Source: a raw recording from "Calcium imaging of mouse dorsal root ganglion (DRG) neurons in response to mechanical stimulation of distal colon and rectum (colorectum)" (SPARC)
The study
The authors image dorsal root ganglia (DRG) still connected to the colorectum ex vivo, apply mechanical stimuli (distension, mucosal shear) and then chemicals, and ask which neurons respond and in which ganglia they lie.

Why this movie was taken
It is one of many recordings surveying ganglia, stimuli and animals, and was not chosen for what it shows. It films the L1 DRG of a 14.8-week female, saline group. VGLUT2 sensory neurons express GCaMP6f (brighter when calcium rises); widefield. The file name indicates mucosal shear (fluid flow along the lining); "lyr2" probably means a second focal layer. Only a small share of a ganglion's neurons serve the colon. Top: fluorescence as deposited, reduced in size. Bottom: same field, aligned, each spot's rise over its baseline relative to its surroundings (black none, white 4%), lightly smoothed. It hides field-wide changes; focus shifts, movement or debris can light it up, and rings or crescents are probably dust. 175 frames, 0 to 34.8 s, about 0.2 s apart; one in 12 of 2100 kept, so brief events can be missed. Onset times and scale are not recorded.

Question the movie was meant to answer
Do any neurons in this ganglion change calcium during mucosal shear, and if so which and when?

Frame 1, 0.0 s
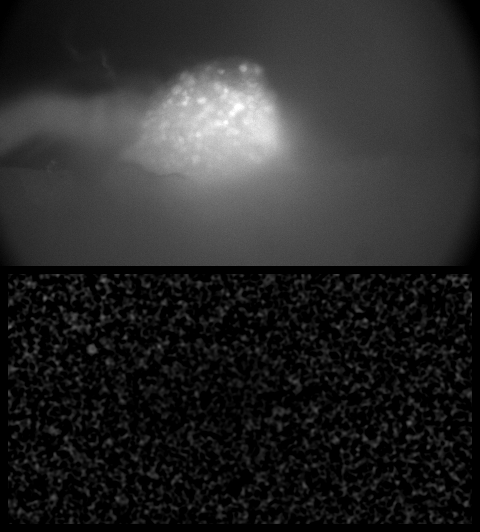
The L1 ganglion sits on its nerve as a mound of packed sensory cell bodies. Each VGLUT2 neuron is pseudounipolar: one axon branch runs to a peripheral target and the other to the spinal cord, and the soma sits off to the side of that path. In colon afferents generally, flow across the lining would open mechanically gated channels in the endings. Spikes then travel up the axon and invade the soma, where voltage-gated calcium channels let calcium in and GCaMP6f brightens. It typically rises within tenths of a second and decays over about a second, so the soma reports firing that began in the gut. The experiment asks which of these neurons, few of which serve the colon, are driven by shear.

For now the ganglion looks quiet. Many somata glow individually, but that resting brightness reflects indicator expression, resting calcium and depth as much as activity. Out-of-focus cells add the haze beneath them. The change map shows only noise over the ganglion, with no soma-sized rise. Its one compact spot lies outside the cell-body mound, near the upper edge of the attached nerve and a loose fibre, where somata are not expected; it is probably drifting debris. Whether shear has begun is unknown.

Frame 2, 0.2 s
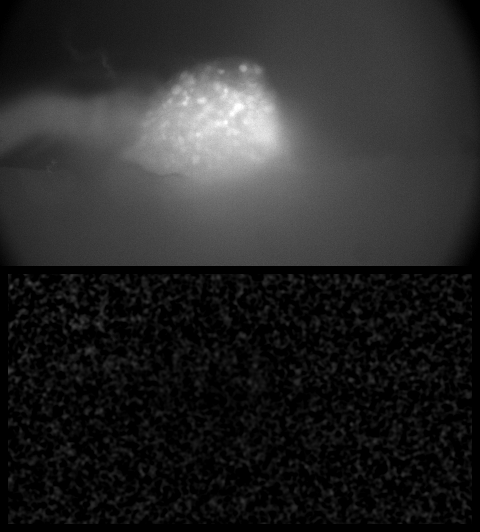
The ganglion's neurons stay at rest: no soma brightens above its neighbours, and the mound of cell bodies looks the same as 0.2 s earlier. If a colon afferent had begun a sustained burst, calcium would build up in its soma and leave a compact, cell-sized rise lasting several frames, and none is present. A lone spike or two could still be missed, because the calcium it admits may lift GCaMP6f fluorescence by less than the noise here, especially through the haze of out-of-focus cells.

The compact spot beside the nerve has nearly vanished, leaving only a faint smudge. Such a quick loss, faster than a soma usually clears calcium, fits the earlier guess of drifting debris or a noise fluctuation better than neural activity. This silence cannot yet be read as insensitivity to shear, since flow may not have started.

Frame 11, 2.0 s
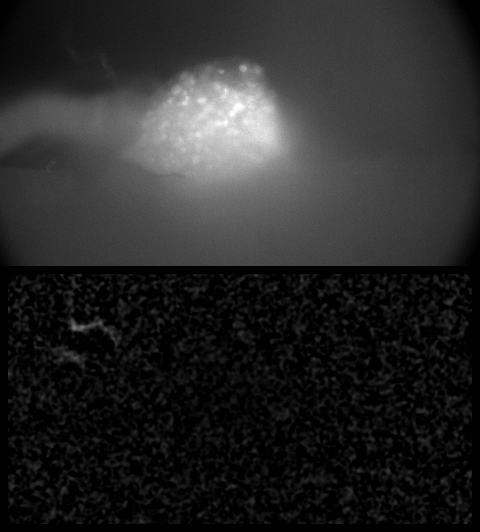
The ganglion's neurons remain quiet through 2.0 s: no soma-sized rise appears over the cell-body mound, so there is no sign of a colon afferent firing a sustained burst. Brief or weak firing could still be hidden.

What changes lies outside the somata. A thin, bent streak follows the loose fibre above the nerve, with a fainter patch along the nerve's upper edge. Both strengthen around 0.8 s, weaken, then return in nearly the same shape at 2.0 s. This corrects my earlier reading of drifting debris or noise: the signal recurs in place, so it is probably the tethered fibre swaying and the nerve edge shifting slightly with it. Calcium in axons is a weaker explanation, because active axons should brighten along the nerve's course rather than on a loose strand beside it. Bath flow or tissue movement could drive the sway, but it does not tell us that shear in the colon has begun.

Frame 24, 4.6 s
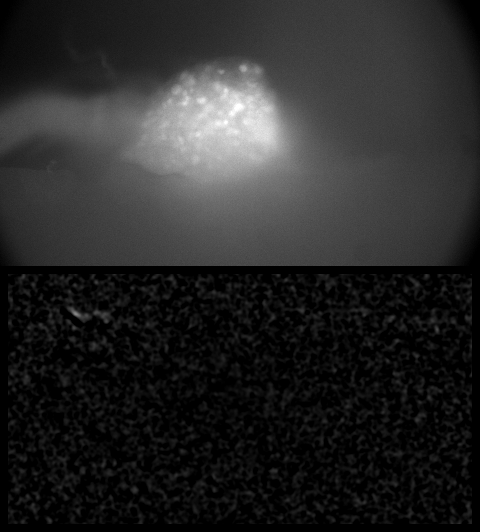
The ganglion's neurons still show no convincing response through 4.6 s. A faint patch over the upper part of the mound at 4.2 s barely exceeds the noise and is gone by 4.6 s, so I would not count it as a calcium transient. A soma driven by a sustained burst should stay bright over successive frames as calcium builds up faster than it is pumped out.

The loose fibre stays put for nearly the whole interval. Its steady streak in the change map means it rests slightly off its average position, not that it is active or swinging. At 4.6 s the map shows a bright-dark pair, gain on the outer side and loss facing the nerve, as a displaced strand would leave. The fluorescence itself still shows the strand in its usual place, and the map blends neighbouring frames, so at most a movement is just beginning. The ganglion's overall glow dips by about 0.3% at the same moment, probably a small mechanical nudge. The nerve-edge patch fades by about 3 s while the fibre streak persists, so my suggestion that the two shift together looks weaker.

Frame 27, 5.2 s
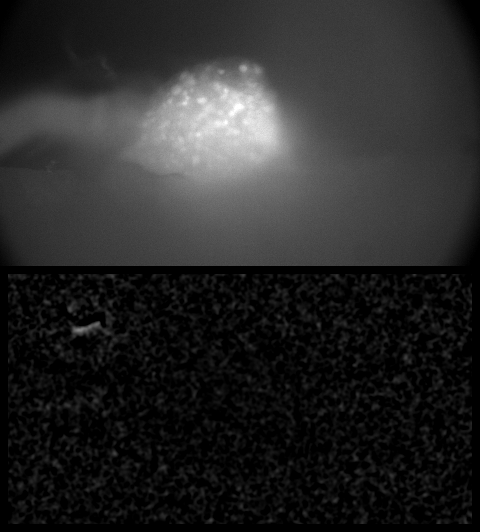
The ganglion's neurons stay quiet through 5.2 s. No soma-sized rise stands out over the mound, so no colon afferent shows the calcium build-up expected from sustained firing, though weak or very brief firing could still be missed.

The loose fibre beside the nerve is jerked out and back. At 4.8 s it is flung away from the nerve by roughly a twentieth of the ganglion's width; by 5.0 s it is home, and by 5.2 s it has overshot slightly toward the nerve. A calcium transient would rise and decay in place, so this reversal makes a moving strand by far the better explanation. With frames only every 0.2 s its true rhythm may be faster. The jerk may matter for timing. In two other shear recordings of this ganglion the strand also jerks abruptly 3 to 5 s in, and under distension it jerks at each step-like change of the ganglion's brightness, which probably marks a pressure step. The onset of flow in the colon, tugging on the attached tissue, is therefore a plausible trigger, though a pump or bath disturbance would look the same.

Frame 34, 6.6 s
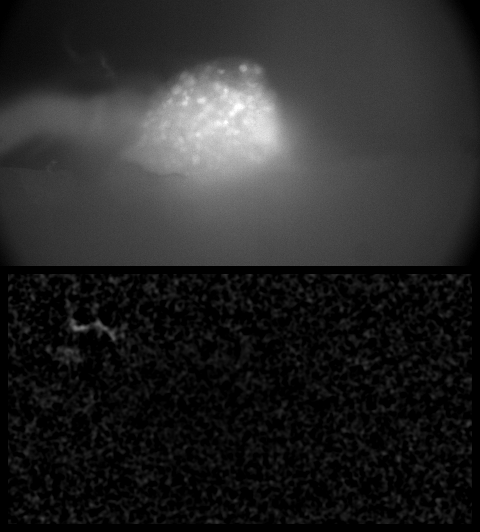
The ganglion's neurons remain quiet through 6.6 s, with no compact rise over the mound that outlasts the flicker. The somata also show no paired bright and dark edges, so the ganglion itself is steady and movement is unlikely to be masking a strong response. That leaves three readings: shear has not started, this focal layer holds few colon afferents, or their firing is too weak to lift somatic calcium above the noise.

The loose fibre swings a second time before it settles. The fluorescence shows it flung outward again at 5.4 s, almost as far as at 4.8 s, and the fragments in the change map are that excursion averaged with its neighbours. It is home at 5.6 s, overshoots toward the nerve at 5.8 s, and lies still in its usual bent shape from 6.0 s. This is the damped rocking of a tethered strand after a jolt. The nerve-edge patch reappears at 6.6 s, but the streak was present from 6.0 to 6.4 s without a clear patch, so the two are at most loosely coupled.

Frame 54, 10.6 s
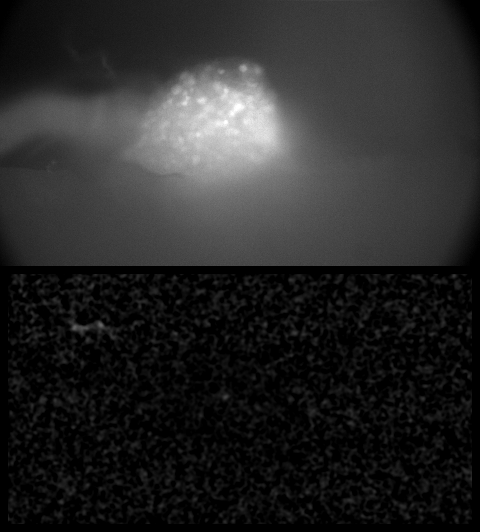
One neuron near the middle of the mound probably starts to take up calcium. At 10.6 s a compact spot about the size of the smallest cell bodies appears within one frame, with nothing there up to 10.2 s. It rises about 1.3% over its surroundings when averaged over a cell-sized disc and about 4% at its centre, making it the clearest rise among the cell bodies so far. The ganglion does not shift and the loose fibre lies still at that moment, so movement does not explain it. In a similar mouse preparation a single action potential usually lifts somatic GCaMP6f by more than 3% (PMC6513768), so one spike or a very short burst arriving along an axon would suffice. A passing fluorescent fleck is the main alternative. If calcium is entering, the spot should fade in place over about a second. Without a shear onset time, spontaneous firing also remains possible. The other somata stay quiet.

The loose fibre keeps its bent shape until 10.0 s, then loses signal at its ganglion-facing end by 10.6 s, while the nerve-edge patch fades after 9.2 s. These are changes of a pixel or less, consistent with slow passive drift.

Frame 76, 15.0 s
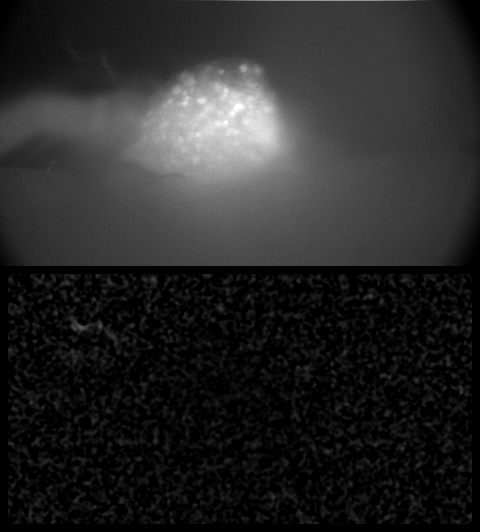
The candidate neuron in the middle of the mound gives a brief transient: up within one frame at 10.6 s, still bright at 10.8 and 11.0 s, then fading unevenly to baseline by about 12 s. It peaks in the change map at 10.8 s, more strongly than any other spot over the cell bodies so far, so a single-frame noise peak is unlikely. A fast rise and a decay within about a second or so in one place are what GCaMP6f gives after one spike or a very short burst, and sustained firing would have kept the soma bright. I would call it a probable, weak calcium transient. One doubt remains: its outline stretches into a short streak at 11.0 s, which a soma should not do, so noise on the fading signal or a passing fleck is not excluded. A slight rebound at 13.0 to 13.4 s is within the noise. Shear could have driven the event, but a lone spontaneous spike would look the same. No other soma rises convincingly.

The loose fibre regains its full bent shape at 11.4 s, weakens at 12.0 s, strengthens through 13.6 s and fades again. The nerve-edge patch roughly follows, so a small shared drift of the tissue is more plausible than I last allowed.

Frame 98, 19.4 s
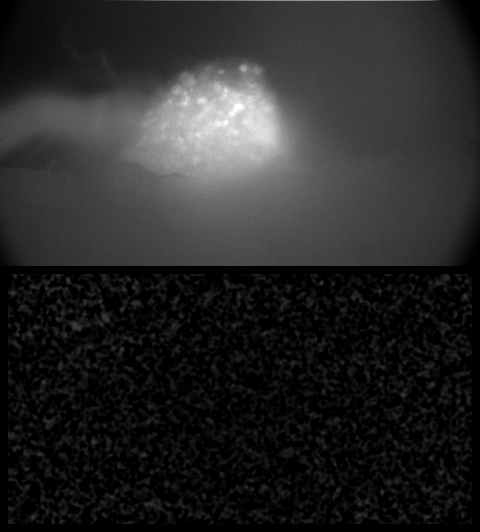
The ganglion's neurons stay at rest through 19.4 s, more than halfway through the recording. No soma gains a compact rise that holds from frame to frame, so no visible colon afferent is firing hard enough to load its soma with calcium. The flicker is somewhat weaker over the mound than around it, probably because bright tissue gives steadier fractional values, so a strong transient should stand out. Haze from deeper cells could still dilute a weak one. Without the shear onset time, the silence cannot separate unstimulated from insensitive neurons.

The loose fibre strengthens at 15.8 s, nearly vanishes by 16.4 s, returns at 17.2 s and then fades, leaving only faint fragments at 19.4 s. The nerve-edge patch is clearest at 15.8 and 17.2 s, when the fibre is too, which strengthens the case for a small shared tissue movement. The fading probably means the strand has settled near its average position, rather than that any axon has stopped firing.

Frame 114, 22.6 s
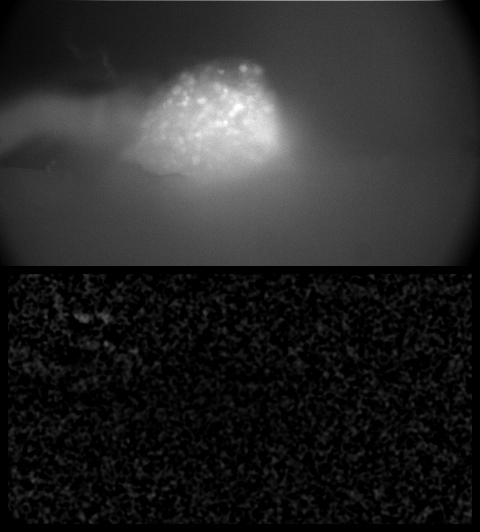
The ganglion's neurons remain quiet through 22.6 s: no compact rise over the mound holds from one frame to the next, so no visible soma shows the calcium load of sustained firing.

The loose fibre slowly drifts outward from the nerve. It is almost lost in the noise at 20.0 and 20.4 s as it passes its average position, re-emerges faintly by 21.6 s, and is clearly stronger at 22.6 s on the outer side, with a dark band facing the nerve. The total creep is only a pixel or two. Weaker patches also spread along the nerve's upper edge toward the ganglion at 22.6 s. Calcium entering active axons could brighten the nerve, so this deserves a check, but the fluorescence there does not rise above the rest of the nerve and ganglion, and the nerve's outline does not move outward. Because the change map measures each spot against its surroundings, a strand that vacates the area beside the nerve can make the nerve edge look brighter than it is. Axonal firing is therefore unsupported here, and no soma rises.

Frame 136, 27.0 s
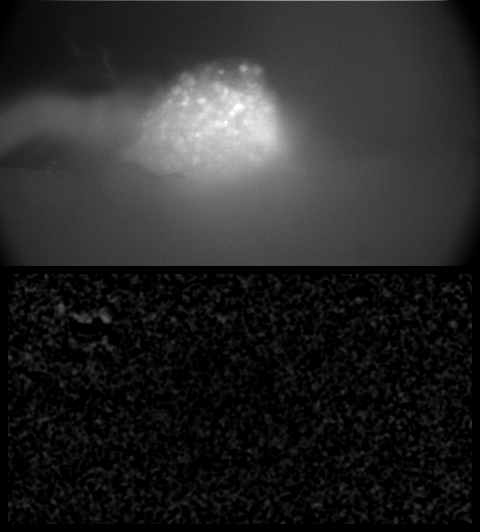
The ganglion's neurons stay quiet through 27.0 s. No soma over the mound gains a rise that persists, so no visible colon afferent is firing hard enough to load its soma with calcium, although weak firing or cells outside this focal layer could still be missed. At 25.4 s the ganglion dims by about 0.3% in one step, which the change map hides; the cell-free background dims too, so this is probably illumination or focus rather than calcium.

The loose fibre lies a pixel or two outward of its earlier position. Its signal weakens by 23.4 s, returns at 24.0 s, is nearly lost at 24.8 s, and at 27.0 s a small abrupt jerk outward gives a clear streak with a dark band on its nerve-facing side. The patches that spread along the nerve toward the ganglion at 22.6 s do not last, which further weakens axonal calcium as an explanation. An ex vivo ganglion has no breathing or heartbeat to move it, so the drive is probably bath perfusion or a tug from the attached tissue, such as a gut contraction or the shear itself. These frames cannot separate those sources.

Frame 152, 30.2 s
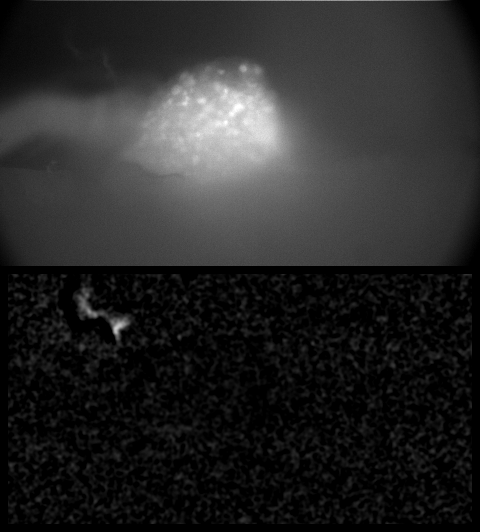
The ganglion's neurons stay quiet through 30.2 s, with no soma gaining the compact, lasting rise of sustained firing. A faint, elongated band near the mound's lower margin at 30.2 s spans more than one cell and barely clears the noise; a slight shift of that edge is more likely than a calcium response.

The loose fibre rocks briefly and then rests outward. Between 27.0 and 28.0 s it moves out, back past its usual place toward the nerve at 27.4 s, and out again, a smaller version of its rocking near 5 s. It then keeps a modest displacement of a pixel or two. At 30.2 s the change map already shows it leaping toward the ganglion, but the fluorescence shows it still where it was. The map blends neighbouring frames, so at 30.2 s a large swing is only about to begin. A calcium rise in an axon would not move a strand, so a mechanical nudge is the only good reading of the rocking. Whether it came from the bath, a gut contraction or the stimulus cannot be told. The absence of a soma response does not settle that, because shear could run without driving any cell in this layer.

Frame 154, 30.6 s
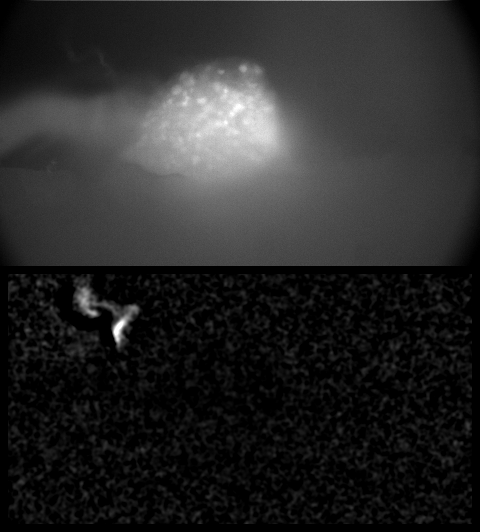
The whole ganglion is jolted at 30.4 s. The mound of cell bodies brightens by about 1.1% in a single frame, most on its nerve side, where it reaches about 2.5%, then falls about 0.5% below its former level at 30.6 s; the attached nerve does the same more weakly, and the background outside does not. Calcium cannot rise and then undershoot across a ganglion within 0.2 s, so this is a brief tilt or focus shift of the tissue, not synchronous firing. It also explains the faint band at the mound's lower margin, which is gone by 30.6 s. No soma is left brighter afterwards.

The loose fibre is thrown by the same jolt. At 30.4 s it jumps away from the nerve and toward the ganglion, by more than a tenth of the ganglion's width, and by 30.6 s it has recoiled close to its usual place. The displaced shape still shown in the change map at 30.6 s is carried over from adjacent frames. Fibre and ganglion moving together point to a tug on the preparation or a surge in the bath rather than local flow past the strand alone. A change in the stimulus could cause either, but nothing here proves it.

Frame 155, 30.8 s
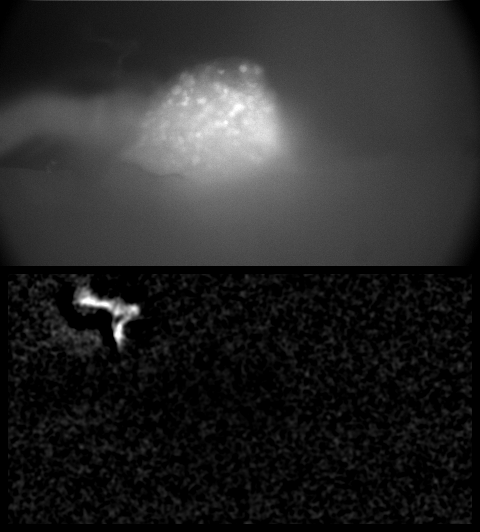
The loose fibre is flung out again, farther than before, while the ganglion's neurons stay quiet. After recoiling at 30.6 s it lies at 30.8 s well toward the ganglion and away from the nerve, with the end nearest the ganglion folded over itself so that it forks around a small dark gap. The dark band on the nerve-facing side marks where the strand used to lie. In the fluorescence itself the strand also looks fainter, so it is probably tilting out of focus. This repeated out-and-back motion right after the jolt to the ganglion fits a flexible strand rebounding from the same tug or bath surge.

A broad, faint rise appears over the nerve's upper edge in the change map. Axonal calcium could do this, but the fluorescence there is no brighter than before the swing. The rise borders the band that the strand vacated, whose loss lowers the local reference, so it is a by-product of the swing. No soma brightens with it, as would be expected if a strong volley were reaching cell bodies in this layer.

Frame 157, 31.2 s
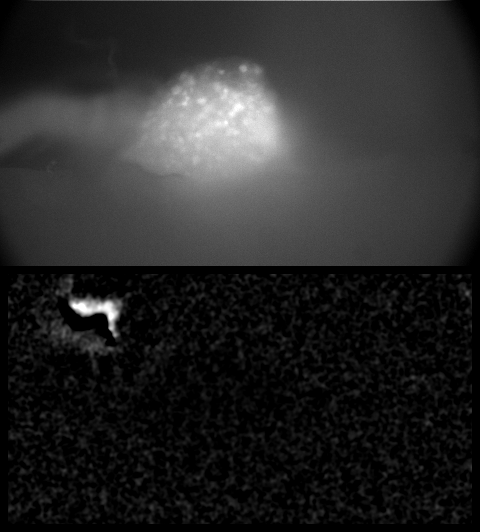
The ganglion's neurons stay quiet through 31.2 s, with no soma-sized rise over the mound, while the loose fibre starts to swing back. In the fluorescence itself the strand moves away from the ganglion, back along the nerve. Its side branch fades at 31.0 s and the small gap closes by 31.2 s, leaving one broad, bent band. That suggests the strand is unfolding, perhaps slightly out of focus, as the bath current or pull eases. It is not yet home, because the deep dark band on its nerve-facing side remains.

The faint rise over the nerve's upper edge hugs that dark band and shifts toward the ganglion end of it by 31.2 s, which supports my reading of a by-product. A thin tail from it into the nerve barely clears the noise. It could mark a slight nerve shift, but axonal calcium cannot be claimed from one faint frame without a responding soma.

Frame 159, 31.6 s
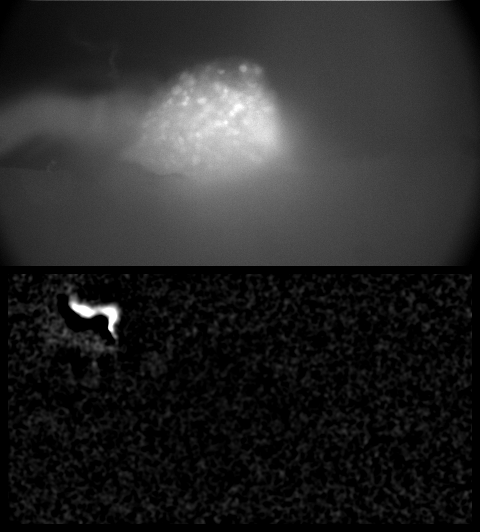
The loose fibre keeps swinging back while the ganglion's somata stay quiet. Its broad, blurred band narrows from 31.2 to 31.6 s into a bright, sharply bent line and edges toward the nerve. This suggests that the strand has unfolded and is returning toward focus as the bath current or pull eases. The return is jerky, since in the fluorescence it comes closest to home at 31.4 s and is out again at 31.6 s. The dark band still marks the place it left, so it remains displaced.

The nerve-edge rise weakens slightly. Its thin tail into the nerve shrinks to a small spot but persists through all three frames, so it is probably not single-frame noise. The nerve's outline holds still to within a small fraction of the strand's movement and its edge is no brighter than before the swing, so neither a nerve shift nor axonal calcium is needed to explain it.

A faint, diffuse patch also builds at the ganglion's margin where the nerve joins. It spans more than one cell and barely clears the noise, so a small tissue shift is likeliest. Blurred, active somata remain possible if it strengthens and resolves into cells.

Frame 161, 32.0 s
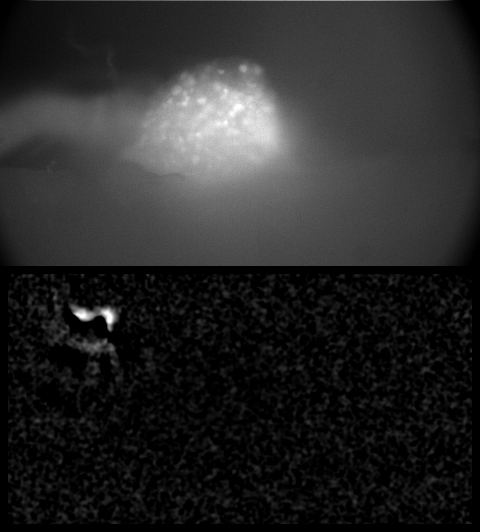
The loose fibre continues toward home, and the ganglion's somata stay quiet. Its bright line barely changes until 31.8 s, then shortens, weakens and moves closer to the nerve by 32.0 s. The dark band it left also shrinks at the end farther from the ganglion, as expected if the strand is settling back over its average position while the bath current or pull eases.

The nerve's upper edge looks relatively brighter in the change map as the fibre's signal falls, with a broad dark patch beneath it and two weak tails running into the nerve. The nerve itself tells a simpler story: its fluorescence there stays slightly below its level before the swing, and its outline has not moved outward. The rise is therefore relative only, set up by the band that the strand has vacated alongside and has not yet refilled. Axonal firing should have brightened the nerve itself, so it is not supported, and no soma brightens.

The diffuse patch at the ganglion's nerve-side margin fades by 31.8 s without resolving into cells, so I would not count it as firing.

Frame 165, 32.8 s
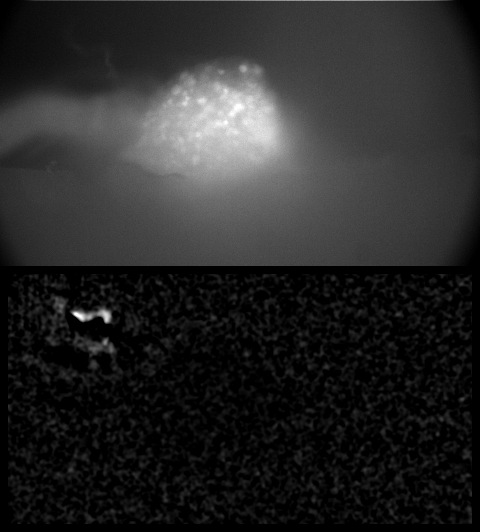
The loose fibre's return is uneven. In the fluorescence it nearly reaches home at 32.2 s, is out again at 32.4 and 32.6 s, and eases back by 32.8 s; the change map, which blends neighbouring frames, turns this into a line that seems to hold still. The strand still rocks rather than resting in a new position, so whatever disturbed it has probably not fully ceased. A faint patch near its outer end, away from the ganglion, comes up from 32.2 s and may be another part of it displaced.

Among the cell bodies, one small spot near the upper side of the mound brightens abruptly at 32.6 s and is weaker by 33.0 s at the latest judged from its trend. It is cell-sized and isolated, but in the change map it is no stronger than noise peaks elsewhere over the mound, so I would not count it as a calcium transient. The remaining somata stay quiet.

The nerve's upper edge keeps its weak relative rise with the dark patch beneath it. Its fluorescence has not risen above the level before the swing, so continuous axonal firing is not supported.

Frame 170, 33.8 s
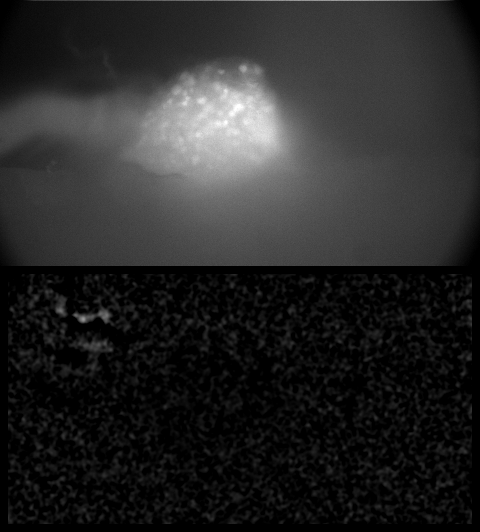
The ganglion's somata stay quiet, while the loose fibre slowly settles toward its average position. Its bent signal drops most between 32.8 and 33.0 s, then fades, and by 33.8 s it is much weaker, though the dark band on its nerve-facing side remains. In the fluorescence the settling is not smooth, since the strand edges outward again around 33.4 s before easing back. This fits a flexible strand losing the last of its swing as bath flow or a pull eases. The patch near its outer end persists and becomes more compact by 33.8 s, so another part of the strand is probably still displaced.

The nerve's upper edge keeps a weak, smoother relative rise, but its small bright spot and the tail into the nerve fade. They fade as the strand refills the band it had vacated, as expected if that loss had set up the apparent rise. The nerve's own fluorescence stays slightly below its level before the swing, so slowly decaying axonal calcium is not supported, and no soma shows a matching load.

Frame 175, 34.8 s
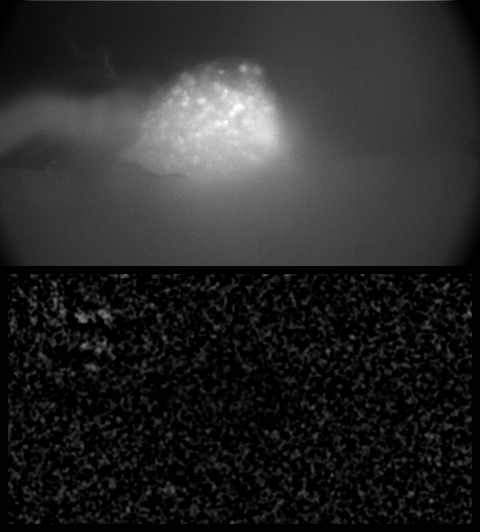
The recording ends with one probable, weak calcium transient in the ganglion, the short event in a mid-mound soma from 10.6 s to about 12 s. Nothing cell-sized rises convincingly over the mound in these last frames to 34.8 s, when flicker increases across the whole field, so the broken-up signals in that last frame say little about the tissue.

The loose fibre and the nerve's upper edge strengthen slightly together at 34.0 to 34.2 s, and the tail into the nerve briefly returns, before all weaken by 34.4 s. The fibre does edge outward then, but the nerve's own fluorescence does not rise, so the joint change again looks like a relative effect of the moving strand rather than axonal calcium.

For the experiment's question, this layer offers at most one candidate responder, and it fired briefly if at all. That is unsurprising for L1, since mucosal afferents make up only about 4% of mechanosensitive fibres in the mouse splanchnic pathway that reaches this level (PMC6288476). Colon afferents may also be insensitive to this flow, too weak to see, or in other layers, and without a recorded onset the transient cannot be tied to shear.

